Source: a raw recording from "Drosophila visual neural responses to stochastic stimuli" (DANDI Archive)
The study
The authors alter ion channel expression in single cell types of the fly's motion-detection circuit and ask how the timing of inputs to the direction-selective T4 (light edges) and T5 (dark edges) neurons sets speed tuning.

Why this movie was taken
It is one recording of many, collected to compare T4/T5 responses in manipulated and control flies; nobody chose it for its content. By its label this is a genetic control (CT1 driver, no manipulation), a living female Drosophila. T4 and T5 in the optic lobe carry GCaMP6f (brighter when calcium rises), imaged by two-photon at 930 nm. Left: fluorescence, fixed contrast. Right: dF/F against each pixel's 25th percentile in this clip, black -64.9%, white +428.6%. The clip covers 0 to 59.69 s in 195 frames, each averaging 4 raw frames (about 0.31 s, taking 13 Hz as the true rate; the series header says 3 Hz). It is the first 780 of 12762 raw frames. The session included random gratings, but the stimulus during this clip is not stored. Stripes or uniform flicker are probably stray stimulus light. Frames appear already motion-corrected; 47 raw frames were moved back, so black margins and jumps may occur. Bleaching is uncorrected. Scale unknown; orientation may be rotated or mirrored.

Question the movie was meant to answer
Does T4/T5 calcium fluorescence change during the clip, and if so where and when?

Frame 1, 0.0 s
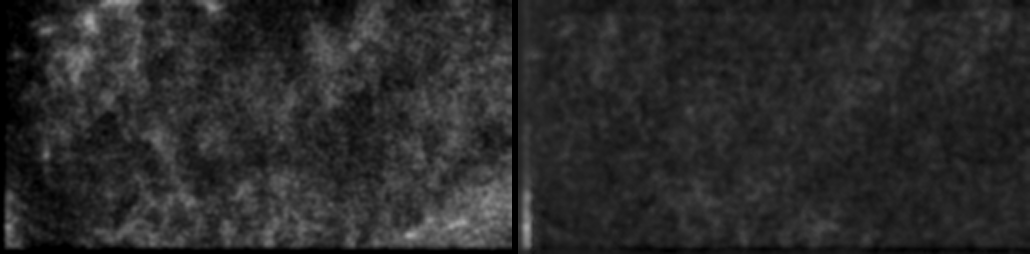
T4 and T5 neurons turn the changing light pattern on the fly's retina into direction signals, and here most of them sit near resting calcium. In other work, each T4 has its dendrite in the medulla and responds to moving light edges, while each T5 has its dendrite in the lobula and responds to dark ones. Both compare inputs from neighbouring points in visual space that arrive with different delays, so motion in the preferred direction depolarises the cell and opens voltage-gated calcium channels. Four subtypes, each tuned to one cardinal direction, send axons to separate layers of the lobula plate. The study changes ion channels in single cell types of this circuit to ask whether input timing sets the preferred speed; this fly is an unmanipulated control, showing the normal response.

GCaMP6f gives a dim, patchy mesh without distinct cell bodies, as expected of neuropil, where many fine processes overlap; it is probably lobula plate, though the frame alone cannot prove that. Brighter patches may hold more indicator or more processes rather than more active cells. The neurons' dF/F is low and nearly even, with only faint mottling close to noise, so no group is clearly responding; the bright strip at one edge is probably a motion-correction artefact.

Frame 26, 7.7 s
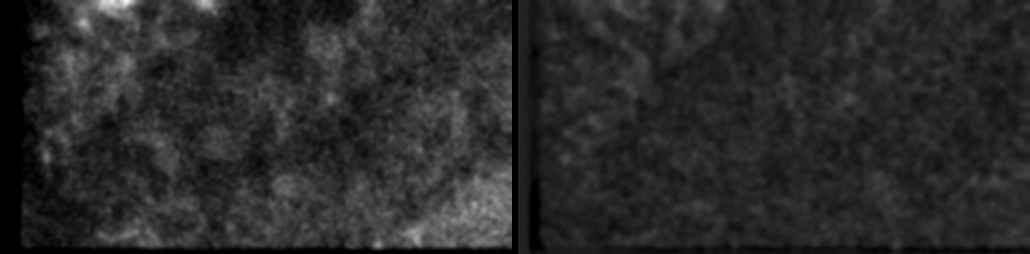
T4 and T5 neurons stay near resting calcium through this interval, with no sustained response across the neuropil. In a living fly, muscle contractions and pulsing of the haemolymph can push the brain through the thin focal plane, bringing different processes into view, so small local changes need care.

From 0.3 to 1.2 s the border of the brighter tissue in the lower corner shows short bright streaks, then a sharp line and a bright spot, nearly all gone by 2.5 s. The border lies further out at 1.2 s, yet the rest of the field has moved by less than 1% of its width, so a sideways shift of the brain does not explain it. A local depth change at the border and a brief calcium rise in processes there both remain possible; other control flies from this study also brighten weakly in their first second. By 7.7 s the neuropil shows rounder patches, and dF/F is slightly higher along strands in the upper corner while the motion-correction margin is wide. These are probably axon terminals or other processes newly in focus. A motion response should instead raise calcium across many neighbouring terminals for as long as their preferred motion lasts.

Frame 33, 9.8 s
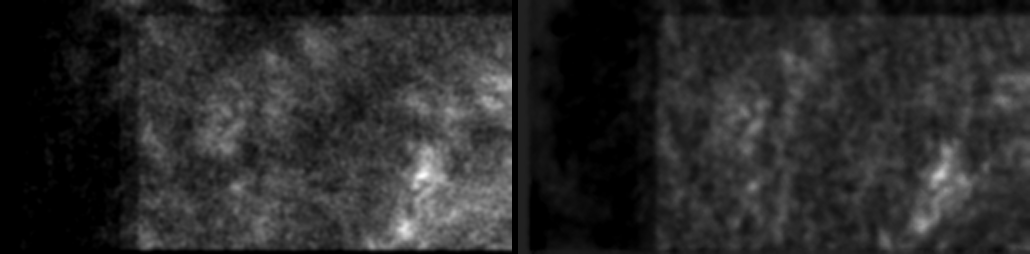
A small group of T4/T5 processes along the border of the brighter tissue, in the lower corner, probably raises its calcium, the clearest candidate response so far. The border processes show a faint dF/F rise at 8.6 s and a distinct streak by 9.2 s. At 9.5 s the streak is at its strongest, about twice its resting fluorescence, and a second patch has brightened further along the border, while the surrounding neuropil keeps its texture and position. Local brightening in otherwise steady tissue fits calcium entering active terminals better than sideways movement, though a slight change in focal depth remains possible. Two other control flies from this study, whose brains barely move, also begin responding between about 7.7 and 8.6 s, so a stimulus delivered at this point of the recording is a likely cause.

At 9.8 s a large motion-correction jump makes the broader dF/F rise and the lost margin unreliable, but the streak persists. The active processes could be terminals in one direction-tuned layer, but without the stimulus record their tuning is unknown.

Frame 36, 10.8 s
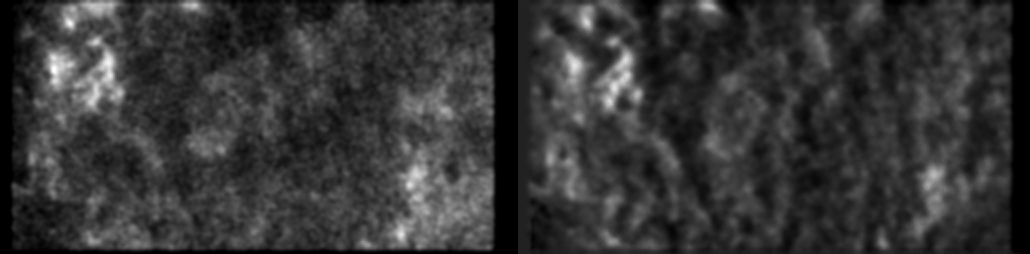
A second group of labelled processes, in the corner diagonally opposite the border streak, becomes the brightest part of the field, probably partly from calcium, although the brain is displaced at the time. At 10.2 s its exposed edge is already bright beside the large motion-correction margin; the group is fully in view but smeared at 10.5 s, then resolves into bright clumps and strands with dark gaps at 10.8 s. The tissue now sits about 3% of the field width to one side of its resting place, so dF/F compares each point with the wrong baseline and looks mottled everywhere. With the tissue matched to its resting position, the clumps are still about twice as bright as at rest, while neuropil in mid-field is only about a fifth brighter, so neither sideways shift nor dense labelling alone explains them. Their onset is hidden, because this tissue lay outside the corrected frame at 9.8 s.

Neurons there could be responding to motion in their part of visual space, but a brain displaced in depth could also bring brighter terminals into focus. The border processes stay bright at 10.2 s and are dimmer by 10.8 s, which fits calcium being cleared or a focus change. Repeated rises in still tissue would favour calcium.

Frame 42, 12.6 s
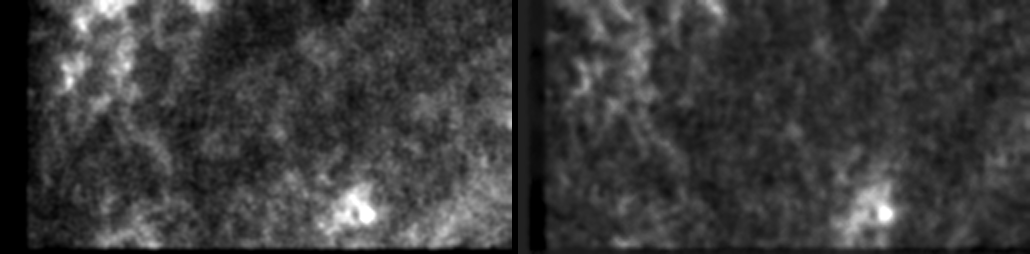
T4/T5 processes now light up one group after another, the strongest evidence so far for visually driven calcium. Processes along the lower edge brighten first near one side at 11.1 s, and successive groups follow toward the border corner, reaching the intensely bright cluster at 12.6 s. Earlier groups dim as later ones rise, and a central patch brightens briefly at 11.7 s. The activity crosses about half the field in 1.5 s. The whole tissue sits 3 to 4% of the field width off its resting place until 12.3 s and then jumps back, but within that stretch it stays almost still, so sideways shift cannot explain the travel; drift in depth remains possible.

Because T4/T5 terminals are arranged retinotopically, an edge sweeping across the eye would probably activate neighbouring columns in turn, with calcium falling as it leaves each receptive field. Two other control flies, whose brains hardly move, show activity crossing the field in the same direction between 11 and 13 s, so a shared moving stimulus is the best explanation, although it was not recorded.

The corner clumps remain nearly twice as bright as at rest after the tissue jumps back, so their signal outlasts the displacement; lingering calcium or a changed depth could both do this.

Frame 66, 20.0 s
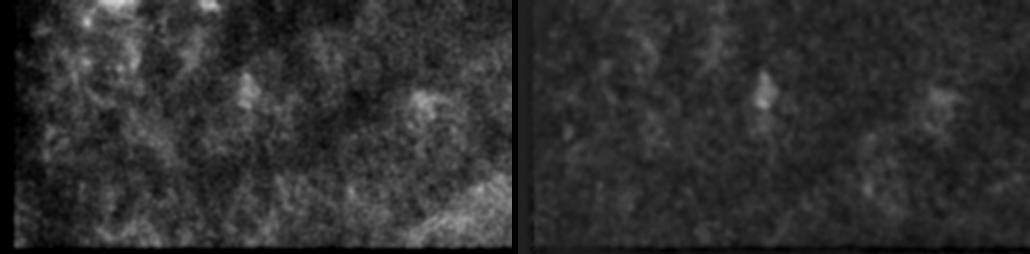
The most active T4/T5 processes return toward baseline, and activity becomes local and scattered rather than sweeping across the field. The intense cluster has lost about a third of its signal by 13.8 s, then fades in place, breaking into small spots and short strands by 16.3 s and leaving only a faint trace at 20.0 s. Its first drop fits calcium being pumped out after strong input ends. The tail of several seconds is long for GCaMP6f, so weak continuing input or slow focal drift probably contributes.

The border streak also brightens again, from about 13.8 to 17.5 s, then fades. A small central patch is raised between about 15.7 and 17.2 s and again at 18.5 s; by 20.0 s a compact group just beside it, toward the upper edge, has become the brighter one. Another group nearer the border, faint at 17.5 s, is also stronger then. Nearby tissue holds its place, favouring local calcium rises.

The corner clumps dim from 13.8 s but flare again at 16.6 to 16.9 s, rising from about a quarter to three quarters above rest within 0.3 s before fading. Such a step in tissue that shifts very little fits renewed calcium better than slow settling of the brain, though a brief focus change is possible.

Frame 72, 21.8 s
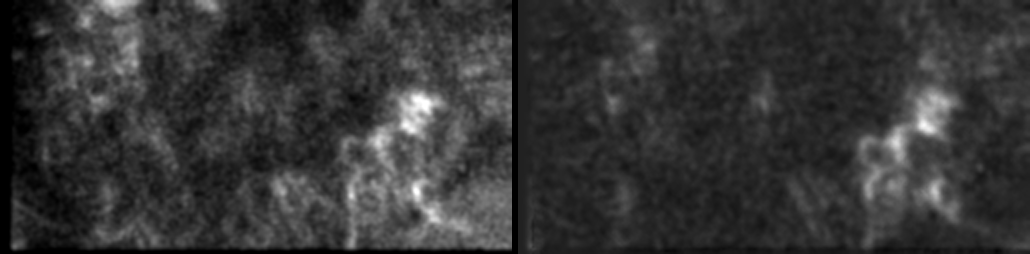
A connected set of T4/T5 processes near the border of the brighter tissue now raises its calcium steeply, probably because a strong visual input has reached them. The group that was faint at 20.0 s brightens briefly at 20.3 s and sinks by 20.9 s, then rises again from 21.2 s. By 21.5 s neighbouring processes toward the lower edge and a strand at the border have joined, and by 21.8 s they form a bright chain of clumps and loops. Most other neuropil keeps its place and its low dF/F, so calcium entry is likelier than sideways movement, though a small depth change could contribute to the sharper loops.

The loops' dark centres are probably unlabelled profiles, perhaps target-cell dendrites, surrounded by active terminals. The central group follows a different course: it fades, recovers at 20.9 to 21.2 s, then fades as the chain peaks. Such separate timing would fit different receptive fields or direction preferences, but the missing stimulus record leaves this open.

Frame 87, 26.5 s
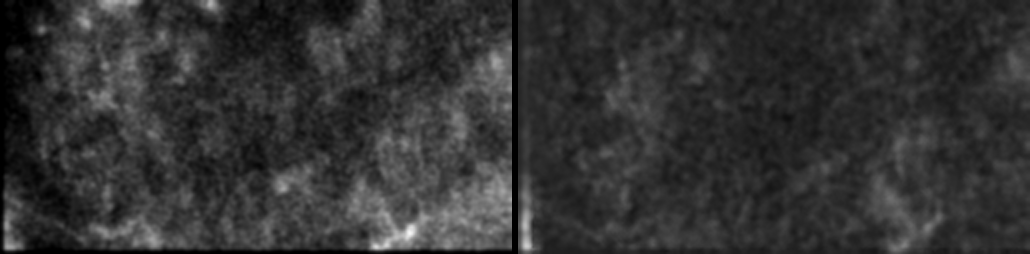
T4/T5 processes in the chain hold raised calcium for over two seconds, and a second wave of activity then travels along the lower edge toward them, probably because an edge crosses neighbouring receptive fields. From 21.8 to 24.0 s the chain stays in place beside a fixed dark notch at the border; its upper clump dips near 23.1 s and recovers by 24.0 s, which fits sustained or repeated input. A lower-edge group far from the border lights up at 23.1 s, the next ones at 23.4 and 23.7 s, and by 24.3 s a looped group beside the chain, which had flared weakly at 22.8 s, is strongly active. By 24.6 s the brightest clumps lie between that group and the border. This wave follows the direction and pace of the one at 11.1 to 12.6 s, almost exactly 12 s later, in tissue that barely shifts, and two other control flies show the same travel in these seconds. A repeated visual stimulus explains this far better than brain movement.

Processes in the opposite corner also brighten at 23.4 to 24.6 s while landmarks hold, so calcium deserves weight there.

By 24.9 s the chain's loops give way to different strands, and by 26.5 s dF/F is low almost everywhere, so calcium has probably fallen across several groups. The border's bright spot resembles that at 1.2 s; a change of focus there remains possible.

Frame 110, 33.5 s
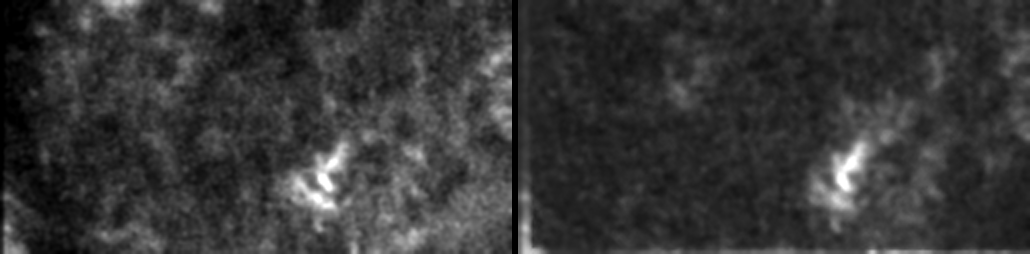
T4/T5 neurons settle close to resting calcium for several seconds, then become strongly active in one group after another, probably because visual input is crossing their receptive fields. The border streak and remaining patches fade by 28.9 s, and dF/F is nearly even from 30.2 to 32.3 s. The border still shows in raw fluorescence then, so its outline is mostly baseline labelling, with the streak a temporary addition.

At 32.3 s only processes at the side edge, above the border, brighten faintly. At 32.6 s a clump just inward of them rises, at 32.9 s an upright beaded process beside it lights up, and at 33.2 s a slanting chain runs from it toward the lower edge. By 33.5 s branched processes further inward, at rest less than a second earlier, are the brightest in the field, while the processes that led have dimmed. The centre of activity moves steadily away from the side edge, by roughly a tenth of the field width every 0.3 s. Landmarks along the upper edge shift by less than 1% over these steps and the quiet tissue keeps its texture, so neither sideways movement nor a large change of depth is likely; calcium entering successive groups of terminals fits best.

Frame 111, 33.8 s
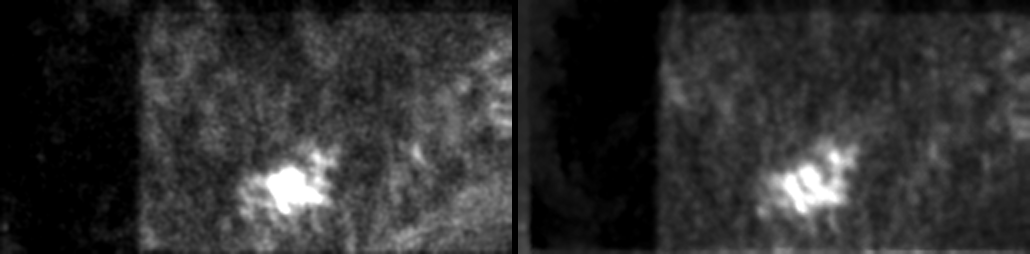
T4/T5 processes in the newly active group raise their calcium further and over a wider area within about 0.3 s, probably because input is still strengthening or is reaching neighbouring columns. Processes on the side away from the border, weak at 33.5 s, now form the brightest part as thick, closely packed clumps. Part of the branch that was brightest at 33.5 s has dimmed. Raw fluorescence saturates at the core and dF/F reaches the top of its scale, so a low baseline alone cannot explain the signal, and the true peak is unknown.

The brain also moved, since a wide motion-correction margin now hides about 15% of the field on one side. The side-edge clumps and a small patch beside the border still line up, and the corrected tissue has moved only about 1%, so a sideways shift is unlikely to account for the spread. The changed shape of the group could nonetheless include terminals brought into focus by a depth shift.

The faint haze between the group and the side edge weakens, so the strong rise stays local rather than spreading across the neuropil. The step continues the inward travel that began near the side edge.

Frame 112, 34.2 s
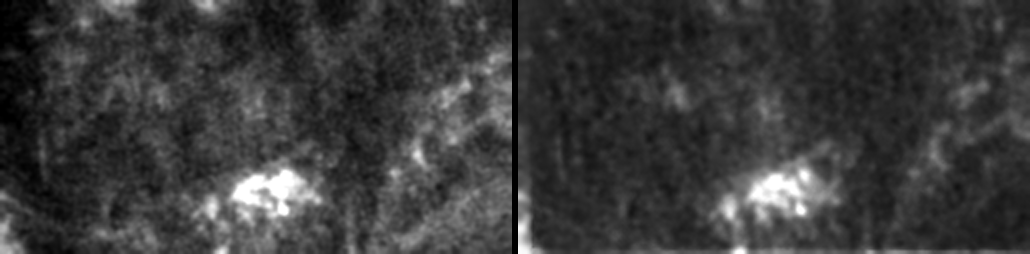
The active T4/T5 processes keep their calcium high, while the centre of activity moves further from the border, probably as input reaches neighbouring columns. The branch nearest the border, brightest at 33.5 s, has sunk to a faint haze. The thick parallel clumps of 33.8 s give way to an arch around a darker gap, and separate small patches brighten ahead of it, toward the lower edge. The patch beside the border holds its place, so a sideways shift of the whole field does not explain this.

The step continues the travel under way since 32.6 s, in the same direction and at a similar pace, as an edge crossing adjacent receptive fields would produce. The motion-correction margin has closed again and the surrounding tissue lies within 1% of its place before the jump, so a depth shift exposing different terminals is possible but now the weaker explanation.

Strands along the border also rise modestly in dF/F, either a weaker response or a slight refocusing. The bright corner on the far side was already raised before 33.8 s; part of its baseline was set while that edge was blank, so its high dF/F does not count as a response.

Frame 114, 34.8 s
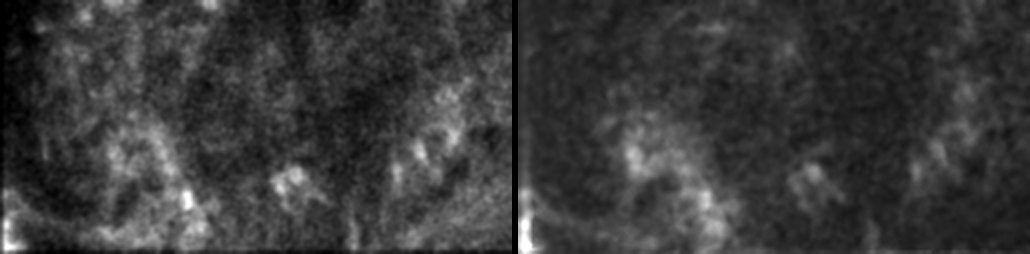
T4/T5 activity probably keeps passing from one group of processes to the next, away from the border, and weakens as it spreads. The arch falls to a faint haze by 34.5 s, while a pair of clumps and a strand beyond it become brightest. By 34.8 s those dim, and a broader, weaker loop of processes lies further toward the far side. Spots along the upper edge and the border's bright spot hold their places, so a sideways shift of the whole field cannot explain a run of steps that has advanced by roughly a tenth of the field width every 0.3 s since 32.9 s. So even a pace fits a moving visual stimulus better than erratic brain movement.

The travel runs opposite to the waves at 11.1 to 12.6 s and 23.1 to 24.6 s, and two other control flies also reverse direction in these seconds. A reversed stimulus could do this, probably through differently tuned subtypes. However, the arch loses nearly three quarters of its signal within 0.3 s, which is fast for GCaMP6f (half-decay about 0.43 s in fly larval motor terminals; PMC4846379), so local movement in depth may contribute.

A small group brightens again where the arch had been, either a fresh input or terminals returning to focus. The border strands change little, so their modest signal does not follow the travelling response.

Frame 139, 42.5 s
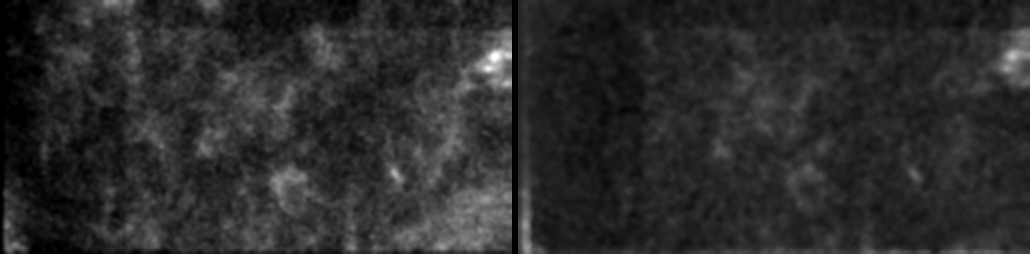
T4/T5 activity completes its crossing of the field and then lapses, leaving smaller groups active at separate places and times. At 35.1 s a cluster of spots and strands on the far side, reaching into the upper corner opposite the border, brightens as the loop before it dims, so the response has crossed from one side of the field to the other in about 2.5 s. By 36.0 s only a faint column remains there, which shrinks to one small patch. The group where the arch had been keeps raised calcium, strongest near 38.2 s, then fades slowly to a faint ring by 42.5 s without moving. Such persistence fits continuing input, though stable focus on dense terminals could contribute. The border strands fade earlier, after a rounded cluster brightens near 37 s.

At 39.4 to 40.0 s processes in the upper corner opposite the border flare to about twice their resting fluorescence, and they are almost back to baseline by 40.6 s while landmarks hold. A rise of this size in steady tissue favours calcium there, and makes calcium a plausible source of the corner signal at 10.8 s.

By 42.5 s another cluster glows at the field's edge above the border. It was faintly raised from 41.2 s, but the brain has just jumped, so movement may exaggerate its increase.

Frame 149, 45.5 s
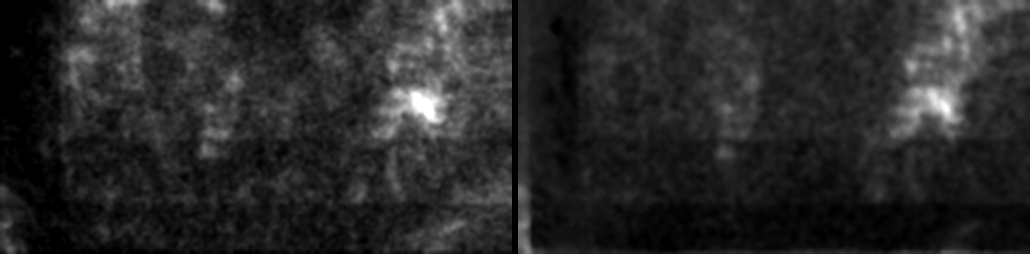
T4/T5 neurons go from brief, separate calcium rises to one strong response above the border, probably because input has reached neighbouring receptive fields there. The edge cluster is nearly gone by 43.1 s as the brain resettles, which supports a movement contribution at 42.5 s, but it flares again at 44.3 s in steady tissue and breaks into small spots by 44.6 s. Upper-corner processes flare at 43.1 s, and a central beaded process is brightest at 43.7 to 44.0 s and faint by 44.6 s. Such brief transients without sideways shift suit calcium better than movement.

The strong response starts at 45.2 s with a short process at the upper edge and a fainter patch below it. By 45.5 s branched processes inward of the edge cluster have joined it, with a saturated core. This is about 12.5 s after the previous travelling response began in the same part of the field. The central process and upper-edge spots still line up to within 1%, so a sideways shift is unlikely to explain it; the step to 45.5 s coincides with a large motion correction, so some terminals may also have come into focus, but the response had begun before it. Blank margins averaged into this frame artificially lower dF/F toward the border, so the response's lower limit is uncertain.

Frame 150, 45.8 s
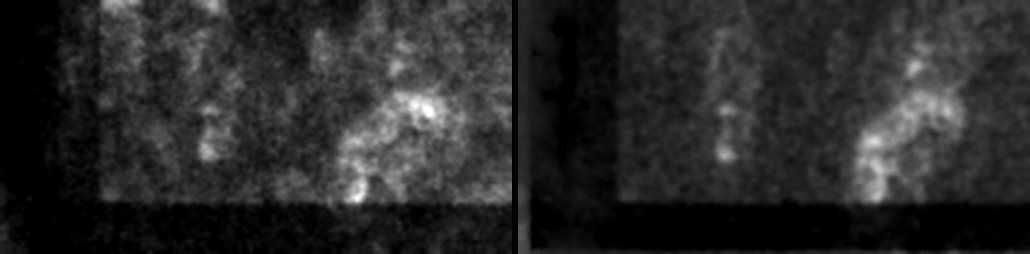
T4/T5 activity above the border probably passes to neighbouring processes within about 0.3 s, shifting away from the upper edge and inward, toward the lower edge and the middle of the field. The strand that reached the upper edge at 45.5 s has mostly dimmed and the saturated core has weakened, while processes below and inward of it now form an arch of clumps and loops with dark centres. Input reaching adjacent receptive fields could produce this handover, as in the response after 32.6 s, whose path this one follows.

Some of the spread is only apparent, because blank margins had diluted the signal there at 45.5 s. However, the surrounding neuropil brightens only slightly while the loops brighten strongly, so that dilution cannot explain them all. The central beaded process and the upper edge hold their places to within 1%, arguing against a sideways shift; the change of shape during continuing motion correction could still include terminals exposed by a depth shift. The tissue along the lower edge, with much of the border, is now hidden, so the response's far end remains unknown.

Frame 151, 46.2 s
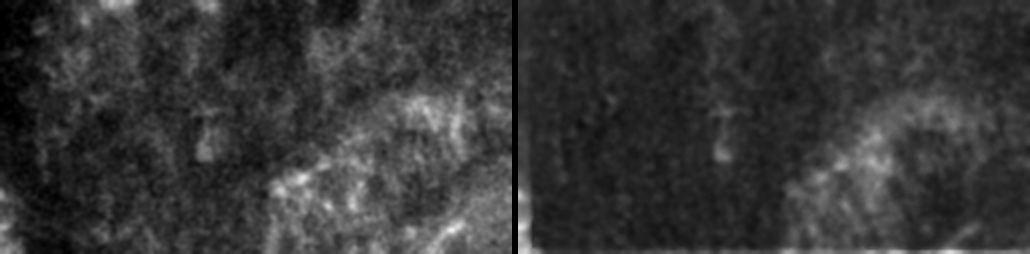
T4/T5 activity above the border weakens at its core and spreads into a broader, fainter arc, probably as calcium falls in the first terminals while input reaches neighbours toward the lower edge. The bright loops of 45.8 s break into small spots, while processes farther toward the middle of the field, already in view but faint then, now form the arc's bright leading end. Their rise cannot be blamed on the vanished margin, although tissue at the lower edge was hidden and its onset is unknown.

The central beaded process keeps its place but dims, arguing against a sideways shift of the whole field. The loops lose both brightness and shape within 0.3 s as the brain resettles, so a depth change may contribute alongside calcium clearance. The border is back in view with only a thin raised strand, and tissue between it and the arc stays low in dF/F, so the response passes by the border rather than running along it.

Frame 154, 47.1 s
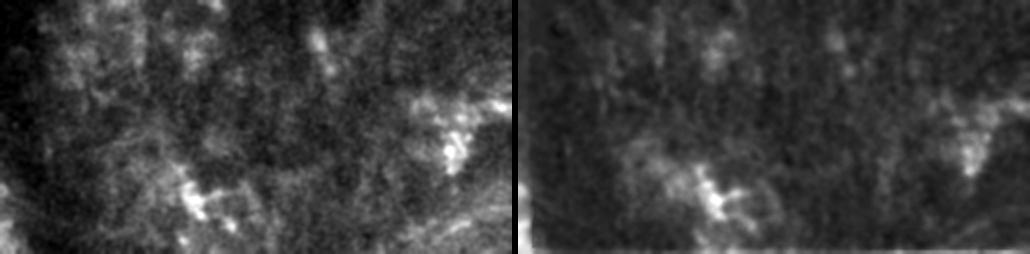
T4/T5 activity passes along the lower edge, away from the border, as neighbouring processes switch on and off in turn, probably because input moves across adjacent receptive fields. As the arc fades at 46.5 s, a branching group lights up at its leading end. One of its branches peaks at 46.8 s, in the same place, while the stem dims. A strand beyond it, faint at 46.8 s, becomes brightest at 47.1 s as that branch sinks to a dim loop. Each process rises and falls where it lies, and the border and upper-edge spots hold steady, so this handover fits calcium better than sideways movement, though a small depth change remains possible. The order, direction and pace closely repeat the crossing that began at 32.6 s, and two other control flies show activity travelling the same way in these seconds, as a repeated moving stimulus would produce.

The arc's remnant above the border dims, then brightens strongly by 47.1 s with a strand reaching the side edge. This separate rise, alongside brief flares near the upper edge, suggests further inputs rather than one simple sweep.

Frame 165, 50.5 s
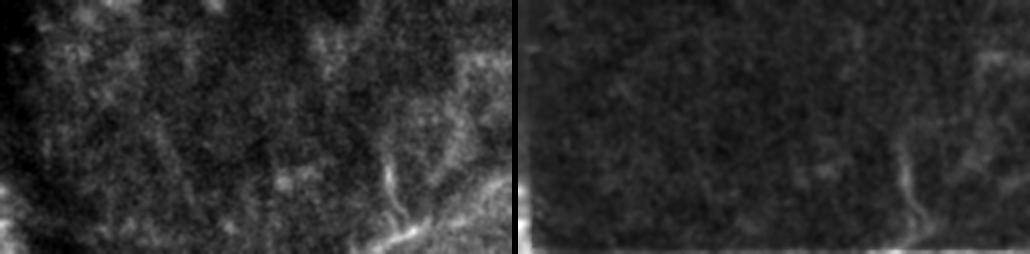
T4/T5 activity completes its passage along the lower edge and then subsides, probably because the moving input has left this patch of visual space. At 47.4 s a diffuse group beyond the branching one is brightest, and by 47.7 s it too has sunk to haze as a compact clump with a thin branch lights up still farther from the border. By 48.3 s that clump has faded, leaving a weak loop near the upper corner. The response has thus crossed the field in about 2.5 s, the same time as the crossing that began at 32.6 s. Upper-edge spots move by little more than 1% of the field width meanwhile, so sideways movement cannot explain the steps; a depth change could still alter which branches show.

Dimmer processes then reappear where the branching group had been, peak near 48.6 s and fade, perhaps from a weaker second input. A thin process joining the border sharpens from 48.6 s, is brightest at 49.2 s and then dims in place through 50.5 s, as the terminals above it fade. It is probably an axon or other connecting neurite. Its slow course could be sustained calcium, but the border sharpens alongside it, so a focus change is equally plausible.

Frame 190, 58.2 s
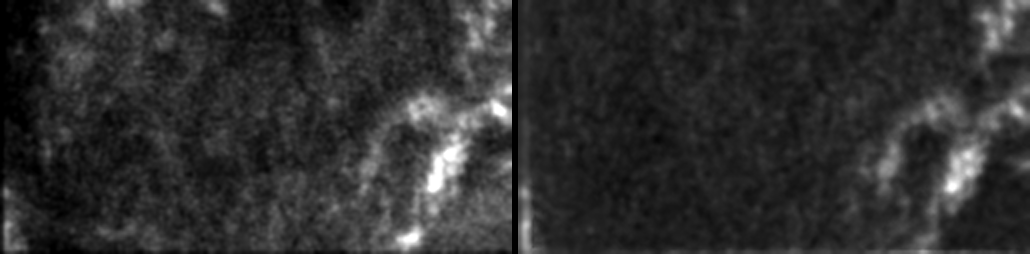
T4 and T5 neurons fall back to resting calcium for about five seconds, then a large group beside the border responds strongly, probably because visual input has returned to its receptive fields. The thin process joining the border is gone by 51.7 s and the border's bright rim by 52.9 s, while the tissue beyond keeps its diffuse glow. dF/F is then nearly even until 56.9 s, apart from a small spot at the side edge near the border.

At 57.2 s a process beside the border begins to brighten, and within 0.3 s it is a strong clump. An arch of processes inward of it, a strand to the side edge and a separate group in the corner above follow, and all are active by 58.2 s, with the clump saturated in raw fluorescence. Upper-edge spots hold their place to within 1%, so sideways shift cannot explain this, though a depth shift could contribute. The tissue beyond the border stays low in dF/F, so its glow is probably baseline signal, not activity.

Activity has now risen near 9, 21, 33, 45 and 57 s, about every 12 s. Two other control flies respond on much the same schedule without large brain movements, so repeated stimulus epochs are the likely cause, not this fly's own behaviour.

